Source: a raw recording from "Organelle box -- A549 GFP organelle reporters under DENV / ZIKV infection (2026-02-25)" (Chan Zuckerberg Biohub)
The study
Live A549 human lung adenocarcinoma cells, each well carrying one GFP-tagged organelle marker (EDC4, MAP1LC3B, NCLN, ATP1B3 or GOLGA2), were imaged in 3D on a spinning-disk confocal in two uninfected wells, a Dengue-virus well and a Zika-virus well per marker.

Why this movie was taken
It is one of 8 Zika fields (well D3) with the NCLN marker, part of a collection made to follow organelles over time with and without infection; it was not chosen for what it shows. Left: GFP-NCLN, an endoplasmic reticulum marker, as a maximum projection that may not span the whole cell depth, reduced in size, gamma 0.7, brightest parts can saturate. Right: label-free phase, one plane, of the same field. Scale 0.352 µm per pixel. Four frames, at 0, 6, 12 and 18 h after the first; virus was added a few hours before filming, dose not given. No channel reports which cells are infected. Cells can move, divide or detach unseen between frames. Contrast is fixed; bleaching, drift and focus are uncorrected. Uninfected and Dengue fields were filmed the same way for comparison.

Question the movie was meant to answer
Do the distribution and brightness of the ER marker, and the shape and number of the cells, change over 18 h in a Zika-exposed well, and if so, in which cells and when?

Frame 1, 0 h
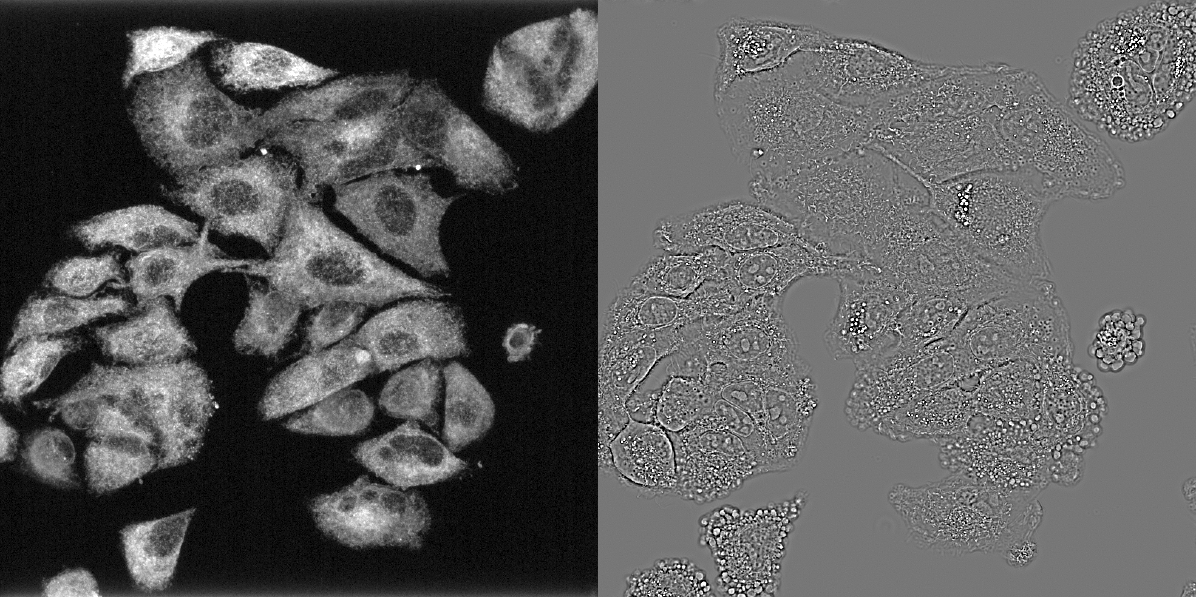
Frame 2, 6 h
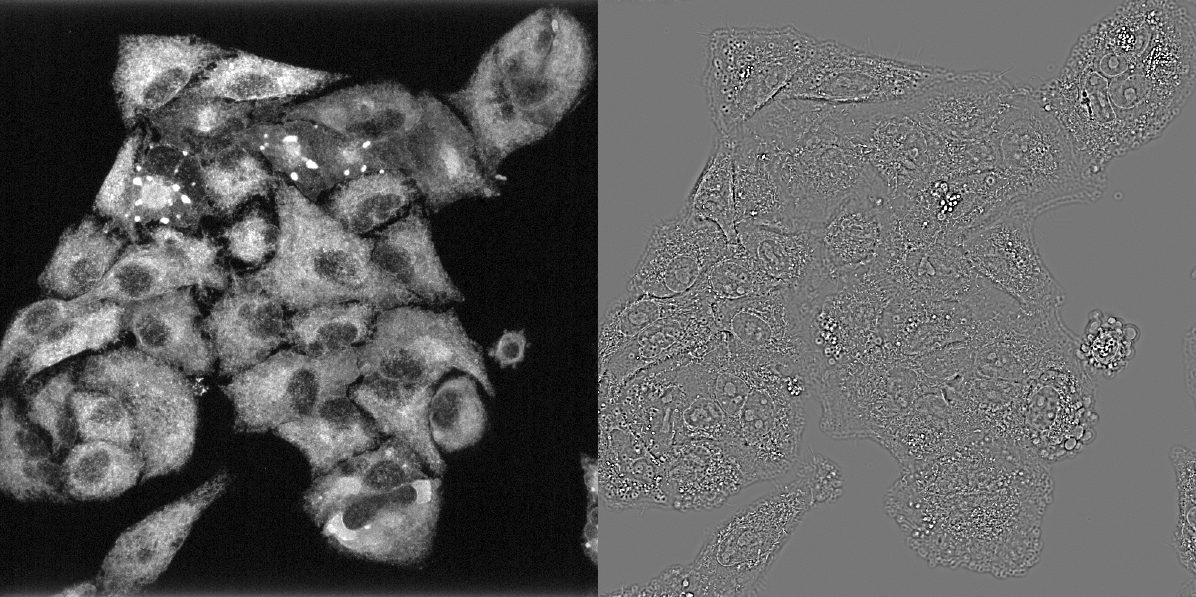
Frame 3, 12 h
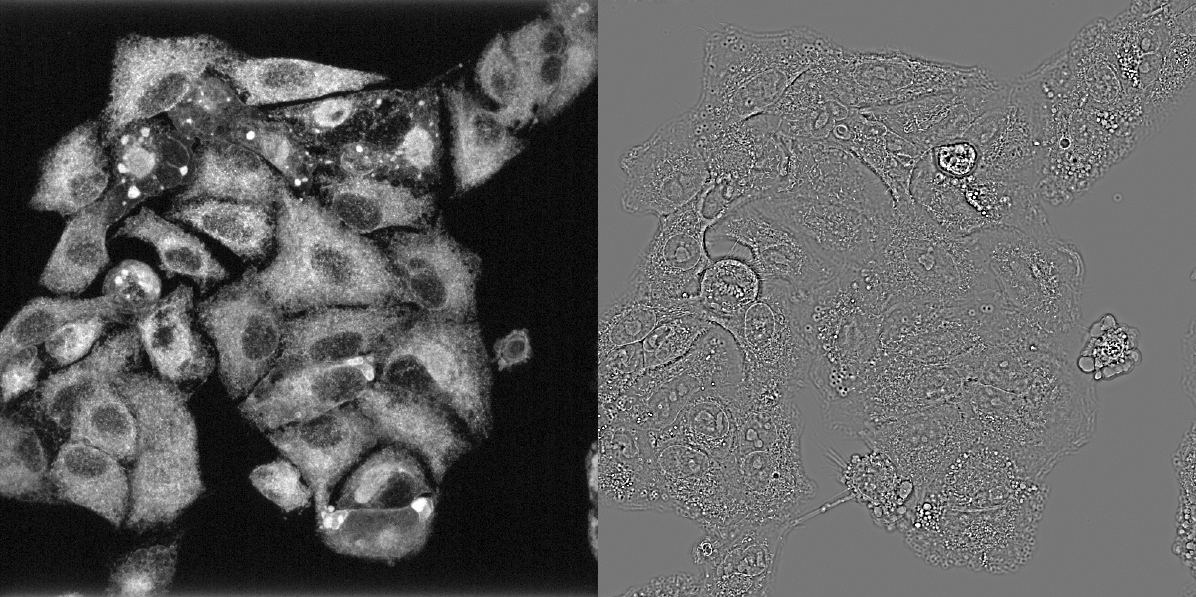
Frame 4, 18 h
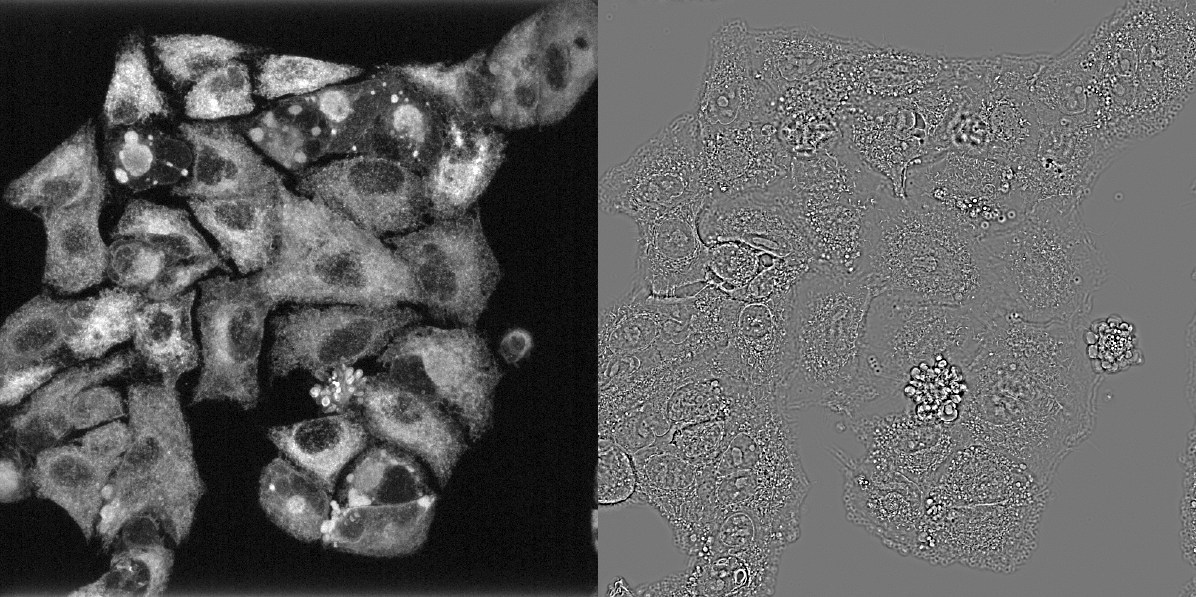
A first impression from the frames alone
ER marker condenses from a fine network into compact bodies while the cells stay spread. Frames: no compact bodies at 0 h. By 6 h about three cells hold many bright NCLN bodies around a dense mass, and by 12-18 h more cells hold large rounded masses in cytoplasm that has lost most of its network signal. Knowledge: Zika gathers ER membrane into perinuclear replication compartments, and overexpressed ER membrane proteins can also stack ER. Inference: existing membrane or tagged protein was redistributed. Unexplained: these cells stay flat and attached for at least 12 h with little visible peripheral NCLN, so either ER remains there without NCLN or the cell tolerates losing it.

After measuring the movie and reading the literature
ER marker gathers into lumps, Zika-exposed cells
In three of three fields from one Zika-exposed well, and in neither of two uninfected fields, some attached lung cells gather a tagged endoplasmic-reticulum protein into a large mass beside the nucleus plus small bright lumps, which resembles published Zika effects although infection of these cells was not tested.

The tests that would settle the cause cannot be run here: there is no infection marker, no second ER marker and no 3D stack, and all Zika fields come from one well. What follows separates what is seen from what is inferred.

Seen: the endoplasmic reticulum marker NCLN changes pattern in a few cells of this field. At 0 h no cell has multiple compact bodies. At 6 h two cells clearly do and a third may; at 12-18 h about three or four do. In the one cell followed, bright regions covering 24-36% of its outline hold 62-77% of its NCLN signal, and the signal elsewhere falls from 0.141 to 0.080. Two other measured cells are less concentrated. The network is dimmed, not gone, and a nuclear rim remains. The followed cell's outline shrinks 16%, and its signal falls 35% against 13% for the field median, so redistribution alone is not the whole account. Its history before 6 h cannot be traced. A maximum projection could exaggerate masses and dimness, but normal neighbours in the same frames argue against an imaging origin.

The pattern was visible in three of three Zika fields, in neither of two uninfected fields from two wells, and in milder form, without many peripheral bodies, in one Dengue field. This was scored by eye and not blind. Automatic counts and contrast scores did not separate the conditions cleanly, and a dark-cytoplasm measure did not rise in the other two Zika fields.

Inferred: ordinary flavivirus biology, about 75%. Live imaging in Zika-infected HeLa cells showed ER clusters arising at many sites, growing, merging and converging into a perinuclear compartment of 50-300 µm² as the network becomes sparser. The followed cell's mass, about 146 µm² at 18 h, fits. In A549 cells, Zika and West Nile virus gather replication vesicles into an asymmetric aggresome-like cluster that delays cell death, one possible reason why such cells stay attached. Tolerance is not universal: an affected cell in another field is replaced by a blebbed fragment.

Open: whether NCLN reports all ER membrane or is itself clumped or lost. The dataset has no paper, and no report of NCLN relocation in flavivirus infection was found. What is left as new is the marker in living A549 cells, so interest is low.

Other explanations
1. NCLN-specific clumping (tagged-protein aggregates, stacked ER, aggresome) with the other ER network intact. For: one marker; at 6 h the small bodies saturate and look brighter than the mass. Against: other ER markers gather similarly in published infection; not seen in uninfected fields. About 17% as main cause. Untested; needs a second ER marker.
2. General stress or early death. For: some affected cells die; signal falls. Against: the left cell stays attached and spread in three frames; the dying Dengue-well cell looks different, shrunken and blebbed. About 6% as sole cause. Untested; needs a non-viral stressor.
3. Imaging or display. A maximum projection favours thick, bright parts and may miss depth, so it could exaggerate the masses and the dim periphery, or merge bodies lying at different depths. It is unlikely to create the pattern: neighbours in the same frame are normal, the phase-dense debris at 12-18 h does not lie on the main masses, and the pattern persists at 18 h with 0-2 saturated pixels in the measured cells. Gamma was undone before measuring; downsizing cannot make bodies of many pixels. One dim rounded object in the right-cell outline at 12 h may overlap debris. About 2%.

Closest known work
Nearest: PMC10754076 (passages read): live super-resolution imaging of an ER marker in Zika-infected HeLa cells. Same: clusters at many sites, growth, merging, convergence beside the nucleus, sparser network; compartments of 50-300 µm² and smaller peripheral ones; also Dengue. Differs: HeLa, a general ER marker, viral protein and RNA staining, finer time sampling.
PMC13288479 (passages read): A549 and neural progenitors with Zika or West Nile virus; asymmetric replication vesicles, with ER (calnexin) concentrated in an aggresome-like cluster that delays cell death. Differs: fixed, antibody-stained, no NCLN; peripheral bodies not noted in the passages read; the calnexin images read about were of West Nile infection.
PMC7708840 (passages read): Zika makes dense tubular matrices in central ER of U87 cells.
PMC9640912 (passages read): live Dengue reporter; perinuclear ER signal rises with infection.
PMC11915877 (abstract only): Japanese encephalitis virus NS1 concentrates ER beside the nucleus.
PMC7505659 (abstract only): NCLN (Nicalin) belongs to an ER translocon.
Left as new: only that NCLN in living A549 cells shows this pattern, and possibly its relative loss in one measured cell. No paper found on NCLN relocation in flavivirus infection.

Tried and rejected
Two automatic body counters were not used: they fire on cell edges and nuclear rims, giving 94 and 47 'bodies' at 0 h where the eye sees almost none. In a check the looser count rose in Zika fields (47 to 86, 40 to 99, 44 to 75) but also in Dengue (21 to 52) and one uninfected field (14 to 35), not the other (38 to 43); this does not separate the conditions cleanly.
A 'dark cytoplasm' fraction did not rise consistently: main 0.019 to 0.034, but ZIKV_2 0.026 to 0.023 and ZIKV_5 0.021 to 0.003. This goes against general peripheral emptying.
A tile contrast score rose in Zika overall (share >3: 0.034 to 0.101, 0.012 to 0.112, 0.092 to 0.154) but also in Dengue (0 to 0.138), was 0.121 in one uninfected frame, and that field's last frame held the highest single tile (6.09). Weak support only.
A neighbour-cell intensity box was misplaced at 0 h and discarded. NCLN over phase showed no obvious phase-dense body under the masses; one phase plane cannot settle this.
'Lost most of its network' was softened: a residual signal and nuclear rim remain.

